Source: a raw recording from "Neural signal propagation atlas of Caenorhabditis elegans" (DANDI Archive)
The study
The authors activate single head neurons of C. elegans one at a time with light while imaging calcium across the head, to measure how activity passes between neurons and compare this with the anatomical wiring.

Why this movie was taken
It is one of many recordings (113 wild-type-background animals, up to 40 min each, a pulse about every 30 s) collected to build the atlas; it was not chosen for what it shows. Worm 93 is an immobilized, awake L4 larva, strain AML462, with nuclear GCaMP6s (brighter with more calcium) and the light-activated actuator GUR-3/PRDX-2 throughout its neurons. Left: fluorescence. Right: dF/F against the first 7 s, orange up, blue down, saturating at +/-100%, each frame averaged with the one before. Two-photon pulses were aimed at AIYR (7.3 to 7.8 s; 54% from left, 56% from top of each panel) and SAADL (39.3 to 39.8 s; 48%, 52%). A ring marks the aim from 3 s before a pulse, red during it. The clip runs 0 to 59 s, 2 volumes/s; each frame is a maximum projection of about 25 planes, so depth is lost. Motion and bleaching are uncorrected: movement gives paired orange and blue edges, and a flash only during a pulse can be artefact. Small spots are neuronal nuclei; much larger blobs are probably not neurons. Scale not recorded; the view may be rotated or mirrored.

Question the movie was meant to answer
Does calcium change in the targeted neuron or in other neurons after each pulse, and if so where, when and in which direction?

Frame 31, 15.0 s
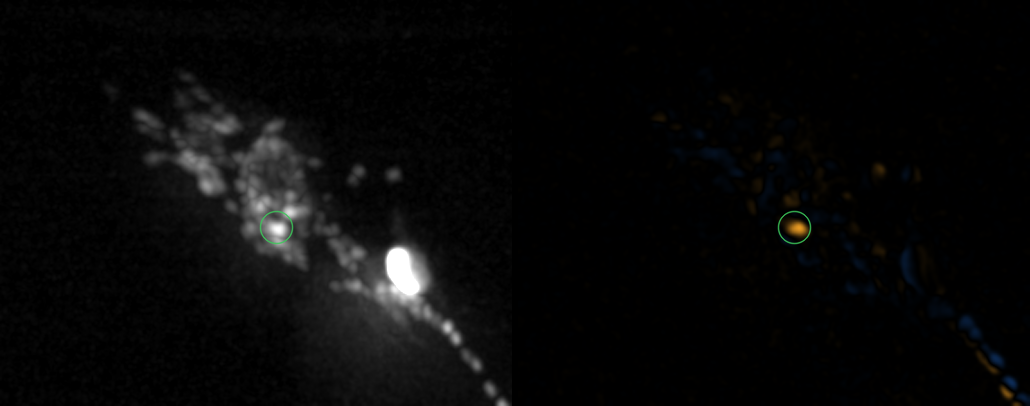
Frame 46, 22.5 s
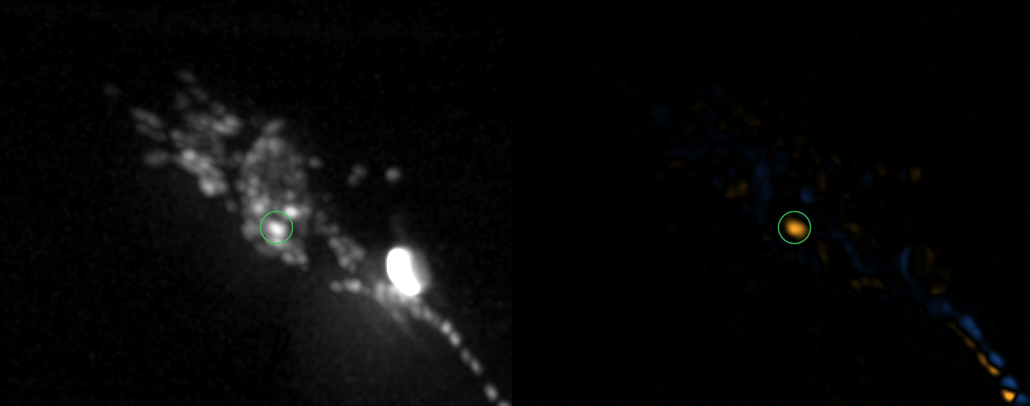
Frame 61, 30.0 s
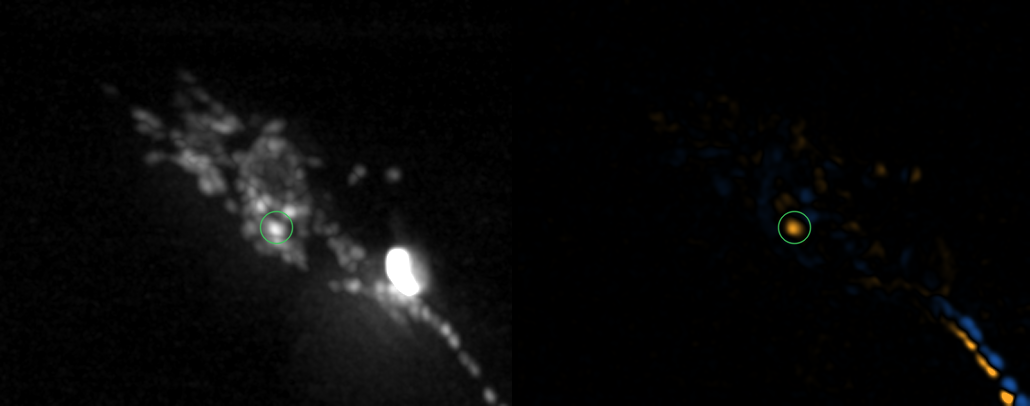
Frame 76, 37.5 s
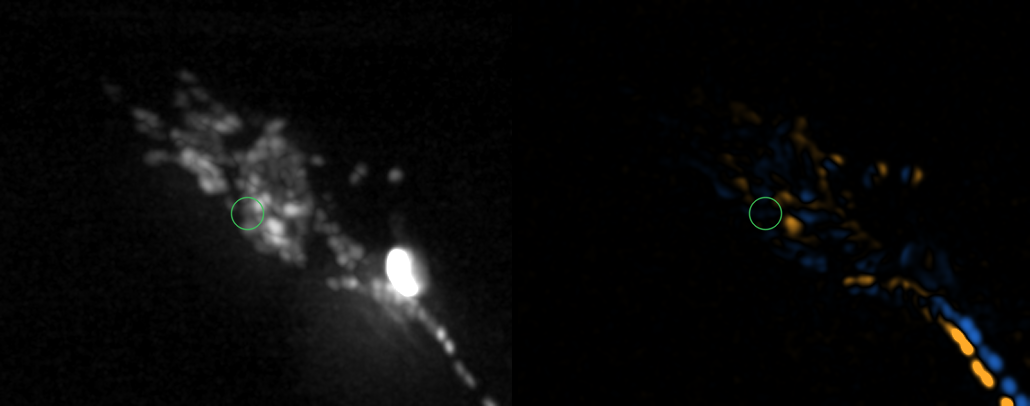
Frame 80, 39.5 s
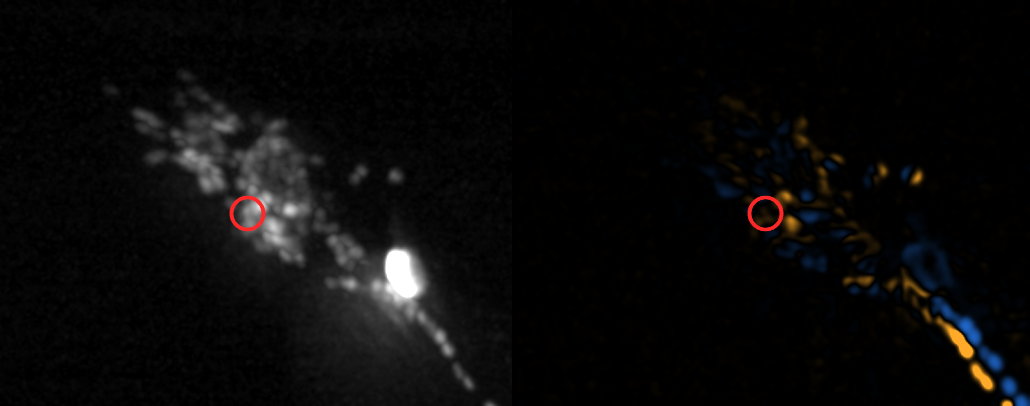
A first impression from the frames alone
A neighbour of AIYR dims slowly for about 30 s after AIYR is activated, then reverses. Frames: from about 13 s one compact nucleus fades in place to roughly half its starting brightness by 43 s. It is a round, unpaired decrease, already clear before the 36-37.5 s posture shift. It disappears around 50-54 s. Inference: tonic calcium may be suppressed by AIYR directly or through other cells, or the cell may follow an independent slow state. The fall keeps deepening as AIYR wanes, so it behaves more like an integrator or a slow peptide effect than a mirror of AIYR. Caution: the apparent recovery coincides with a very bright nucleus appearing almost beside it, so spill-over could produce part of it.

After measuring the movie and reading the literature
One nucleus fades after a nearby neuron's activation
In one trial in one worm, a small nucleus near a light-activated neuron faded in place to about half its brightness over half a minute, but similar fading occurs in movies where other neurons were targeted, so the cause is unproven, and its apparent recovery may be a different nucleus lighting up beside it.

What cannot be tested comes first: there is one AIYR pulse, one worm, no pulse-free comparison, no 3D trace and no cell name. So cause is open.

What is seen: one small nucleus, with a brighter one between it and AIYR, loses signal in place. It falls to about half by 35 s, or by 65-75% at 37-43 s once its bright neighbour is fitted separately. After flicker shared with other nuclei is removed, it is flat to about 10 s and the fall begins at 10.4 s (8.7-12.0), about 3 s after the pulse; without that correction the onset is only bounded to 2.5-11 s, which does not exclude a start before the pulse. Bleaching does not explain it, since the median nucleus stays at 1.00. Sideways drift is small before 36 s. The maximum projection could hide a move in depth; the spot narrows rather than blurs, but this is not excluded. Frame averaging affects only the colour panel, which was not used for the numbers.

The reversal is insecure. Late light peaks about 4 px away, beside a much brighter nucleus that switches on, and a two-position fit assigns it to the new spot. But nearby nuclei shift about 1 px the same way, and a free fit shows full recovery. Same cell or another is undecided.

Is such a fade unusual? Here it is 1 of 62 nuclei outside the moving nerve cord. In five other worms, none with a known AIY target, 12 of 346 meet the same criterion, 8 of them starting within 5 s after their own pulse; in windows not aligned to the first pulse the rate is 2.2%, predicting about 1.4 here. So the fade is within ordinary expectation. Against that reading, pulse-aligned windows hold somewhat more falls than later ones, mostly from the VB2 movie, and some hits may be movement.

Immobilized worms drift between opposing activity states, with AIY active in forward runs and AVA, AIB and RIM in reversals; an opposing-group cell would fade slowly whether AIYR drove it or merely coincided. That is inference. The integrator or peptide idea is untested, since an independent decline would look the same. The nearest paper, the source itself, reports inhibitory connections as averages; all that is left as new is one unaveraged trial. Named traces over all AIYR pulses, against pulse-free time in the same worms, would settle it.

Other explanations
1. Suppression by AIYR, direct or through other cells: about 25%. For: onset 8.7-12.0 s on the corrected trace; the cell starts bright, as visible inhibition requires; AIY is a forward-state cell and reversal cells are low in that state. Against: one trial, unnamed cell, no sham, ordinary base rate, onset uncertain without flicker correction.

2. Depth displacement of this nucleus, or a projection effect: about 18%. For: only a maximum projection of about 25 planes; the nucleus shares flicker with others (correlations to 0.87, amplitude 1.23 times theirs); the cord shifts from about 10 s and the posture changes later. Against: median nucleus unchanged, spot narrows, flicker amplitude ordinary (rank 21 of 78).

3. Bleaching: about 2%. Other nuclei do not fall.

For the recovery only: a different nucleus versus the same one shifted, about 50:50.

Integrator or slow peptide effect: untested; the fitted tau of 24 +/- 9 s equally describes an independent decline.

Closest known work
Nearest: PMC10632145 (opened in passages): same dataset and the same kind of event, reported as averages. What is left as new is only one unaveraged trial in an unnamed cell.
PMC8139836 (opened in passages): AIY is high in forward runs; AVB stimulation raises and AVA stimulation lowers AIY calcium in immobilized animals. Same link of AIY to opposing motor states, reverse causal direction.
PMC8570696 (opened in passages): AIB, AVA and RIM active in reversals, AIY, RIB and AVB in forward runs; RIM has gap junctions with AIY. Makes a slow opposite fall plausible; no AIY pulse with neighbour imaging in the passages read.
PMC7862714 (not opened, abstract only): whole-brain activity is low-dimensional and state-like.

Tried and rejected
Centroid tracking jumped onto the bright neighbour after about 38 s, so the tracked trace is used only to 37 s. The strict in-place detector of a check missed the target itself, so its counts are not used. The detector of checks does find it, but gives movement-related hits on the cord and in crowded patches. Two scripts failed and were rerun. The uncorrected hinge onset was uninformative (2.5-11 s). An earlier leaning toward a second nucleus for the recovery was lowered to even after neighbours were found to shift the same way. Cell identity from position was not attempted: one projection, unknown orientation.

